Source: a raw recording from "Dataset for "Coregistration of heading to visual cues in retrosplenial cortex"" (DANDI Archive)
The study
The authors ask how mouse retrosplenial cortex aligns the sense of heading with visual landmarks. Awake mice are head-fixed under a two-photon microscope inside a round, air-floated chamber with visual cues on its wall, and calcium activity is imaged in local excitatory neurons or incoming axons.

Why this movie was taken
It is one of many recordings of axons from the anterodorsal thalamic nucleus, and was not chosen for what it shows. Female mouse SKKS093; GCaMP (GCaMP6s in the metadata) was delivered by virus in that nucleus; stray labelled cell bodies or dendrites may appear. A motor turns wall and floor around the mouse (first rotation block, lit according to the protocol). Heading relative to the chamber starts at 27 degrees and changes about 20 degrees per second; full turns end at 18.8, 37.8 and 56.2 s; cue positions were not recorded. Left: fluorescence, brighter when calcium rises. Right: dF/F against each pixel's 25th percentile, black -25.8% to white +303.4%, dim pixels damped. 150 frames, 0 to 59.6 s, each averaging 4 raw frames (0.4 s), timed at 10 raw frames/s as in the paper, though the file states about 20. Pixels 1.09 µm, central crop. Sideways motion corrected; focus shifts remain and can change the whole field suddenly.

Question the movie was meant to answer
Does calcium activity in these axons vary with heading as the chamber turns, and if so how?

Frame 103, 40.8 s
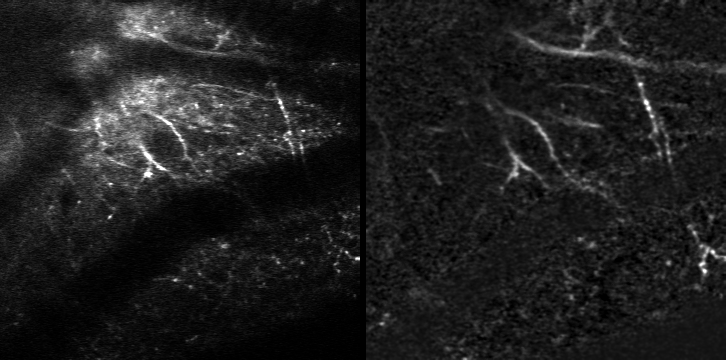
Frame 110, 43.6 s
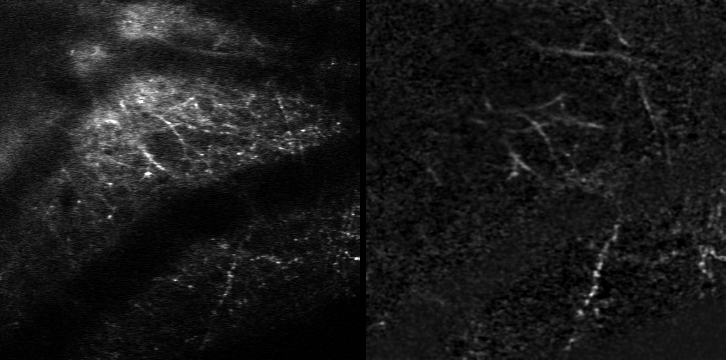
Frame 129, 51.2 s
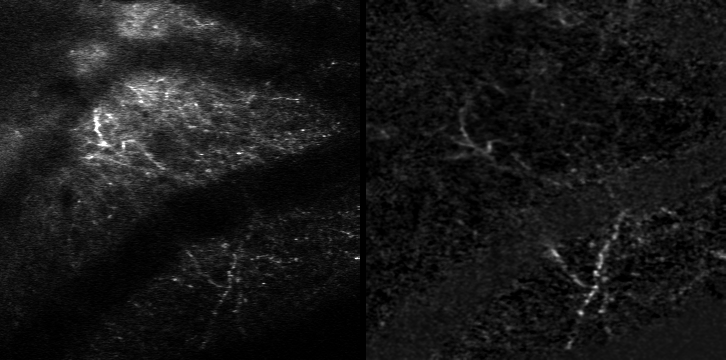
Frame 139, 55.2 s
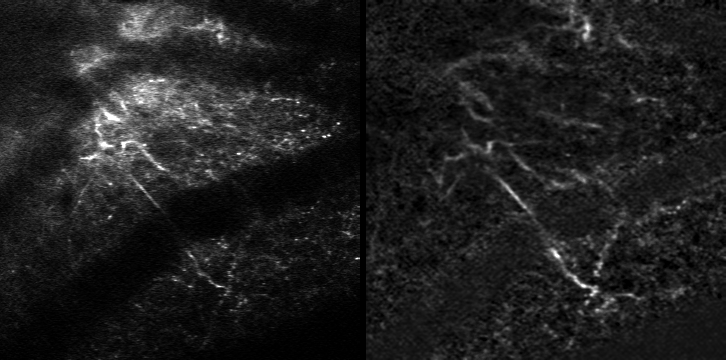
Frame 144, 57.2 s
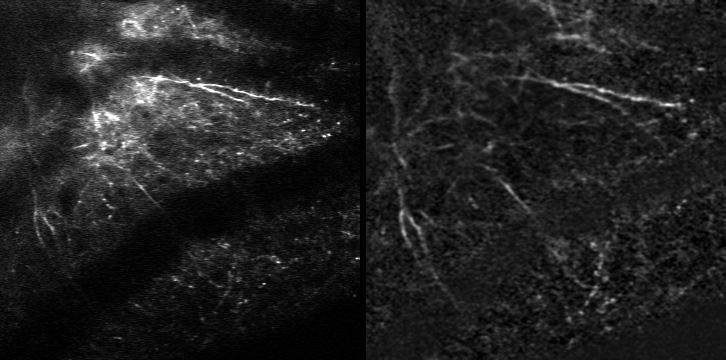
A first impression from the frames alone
Distal beaded chain may hold a plateau of about 10 s while the process leading to it falls silent. Seen: at 42.4 s (41.6 to 42.8 s in the notes) a faint beaded arc seems to continue the curved neurite's end across the vessel edge into the chain. The curved neurite then fades by about 46 s, but the chain stays bright to about 53 s. Known: one GCaMP6s transient clears in about a second or a few, so this needs continued calcium entry. Inference: if arc and chain belong to one cell, this is a compartment-limited plateau (dendritic plateau or persistent local drive) and note 14's argument against one cell is weaker than it looked. If they are separate, the chain is an axon firing over well over 150 degrees.

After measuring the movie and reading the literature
Long-glowing nerve fibre, probably separate from its neighbour
A beaded nerve fibre in the mouse cortex stayed bright for about 14 seconds, but it gave no signal in one of the two bursts of the fibre that seems to lead into it, so it is more likely a separate fibre than one branch staying active while its parent falls silent.

What cannot be tested comes first: no depth stack or structural label exists here, so whether the beaded chain and the curved neurite are one cell is inferred from timing. The case is one chain, one plateau, two neurite bursts.

The plateau is real and longer than reported. The chain steps up at about 41.6 and 43.2 s, stays flat, and is above half-maximum until 57.2 s, about 14 s. Its end decays with a time constant near 4 s, so a flat top of about 12 s suggests continued calcium entry (inference).

The one-cell reading is not supported. The neurite and the arc over the vessel fired together in both bursts, at 19-24 s and 38-45 s, with nearly equal peaks. The chain rose with one of the two; during the earlier one its pixels changed by -0.26 grey levels, no more than displaced masks. Neurite and chain are uncorrelated over the clip (r 0.03), and the arc follows the neurite (0.92), not the chain (-0.17). A faint second strand leaves the chain's top and crosses the vessel beside the arc, as a separate fibre would. A first control for it failed because it included bright vessel edges; inside the vessel only 1 of 244 displaced positions was as bright. The path was picked after viewing.

Other measurements go against me. A dim version of the chain, 22% of its plateau and with its bead pattern, is already there at 38.4-41.2 s, so its rise begins close to the neurite's second burst. Neurite and chain meet end to end in projection. A branch gated by a second input therefore remains possible.

Could processing have made it? Projection could make two crossing fibres look joined; that is my preferred account. Four-frame averaging (0.4 s) cannot make a 14-s plateau but hides propagation. The 60-s excerpt, about three turns, limits the comparison to one earlier burst. I measured the fluorescence panel, not the baseline-divided one. A local depth change is not excluded: nearby texture matches well across onset and offset (0.90-0.94), but nearby brightness fell before onset and texture drifts over the clip.

The epoch spans about 270 degrees of heading and did not occur in the two earlier passes, so it is not repeatable tuning in this clip; its cause is untested. Clear fibres with epochs of 14 s or more appear in three of five other movies, none tested as a pair.

The nearest opened paper is the source, which in the passages read reports averaged unimodal axon tuning. What is left as new is small: one sustained epoch in one unidentified process.

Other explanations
1. One cell, distal plateau gated separately from the parent: about 0.11. For: dim ramp beginning with the lap-3 burst, end-to-end geometry. Against: 0 signal in the equal lap-2 burst although the arc fired fully; second strand; 14 s is far longer than the hundreds of milliseconds quoted for cortical plateaus (abstract PMC4132263).
2. Local depth or tissue change bringing the chain into plane: about 0.09. For: single occurrence, flat top, gradual ramp, slow texture drift, and neighbourhood brightness falling 17.8 to 15.3 before onset. Against: texture beside the chain is as well matched across onset (0.90-0.94) and offset (0.92) as it gets in this clip, and the chain changes together over >130 px.
3. Distal part of the long process lit at about 52 s: about 0.03. Against: the chain does not change at 52 s.
4. Slow indicator or bouton calcium after a short burst: about 0.01. Record says GCaMP6s, paper jGCaMP7b. Against: flat about 12 s, then faster decay.

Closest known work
Nearest opened: PMC10082791 (passages), same data, ADN axons with unimodal heading tuning; tuning is averaged and no long single epoch is described. Left as new: only that one unidentified process had one 14-s epoch in one pass. PMC10932540 (opened, passages): ADN and retrosplenial head-direction units by tetrode, reference can drift; no axon calcium. PMC6664352 (opened, passages): review; boutons report spiking, boutons brighter than flanking axon, about 15% of tuft signals independent of trunk, GCaMP6s single-spike decay 0.55 s; rules used here, not this event. PMC10060165 (opened, passages): indicator kinetics; no jGCaMP7b decay value found. Abstract only: PMC4132263 (plateaus of hundreds of milliseconds), PMC6974354 (tuft coupled to trunk and soma in awake V1), PMC11630621 (long cholinergic plateaus in slices).

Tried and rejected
Traces for nine segments and kymograph. Correlation map: scattered matches outside the chain are not specific, since shifted templates give as many or more. Focus, shift and texture tests. Bead onsets for propagation: 40.0-43.6 s, dim beads poorly defined, unresolved. First strand null failed through bright bank edges (26%), replaced by vessel-interior null (1 of 244). My earlier statement that the chain starts 3-5 s after the neurite was withdrawn after a check. Pixel duration survey fragments the chain and was replaced by the elongated-unit survey, which recovers it (16.4 s from 41.6 s). A check failed on a numpy argument and was rerun.

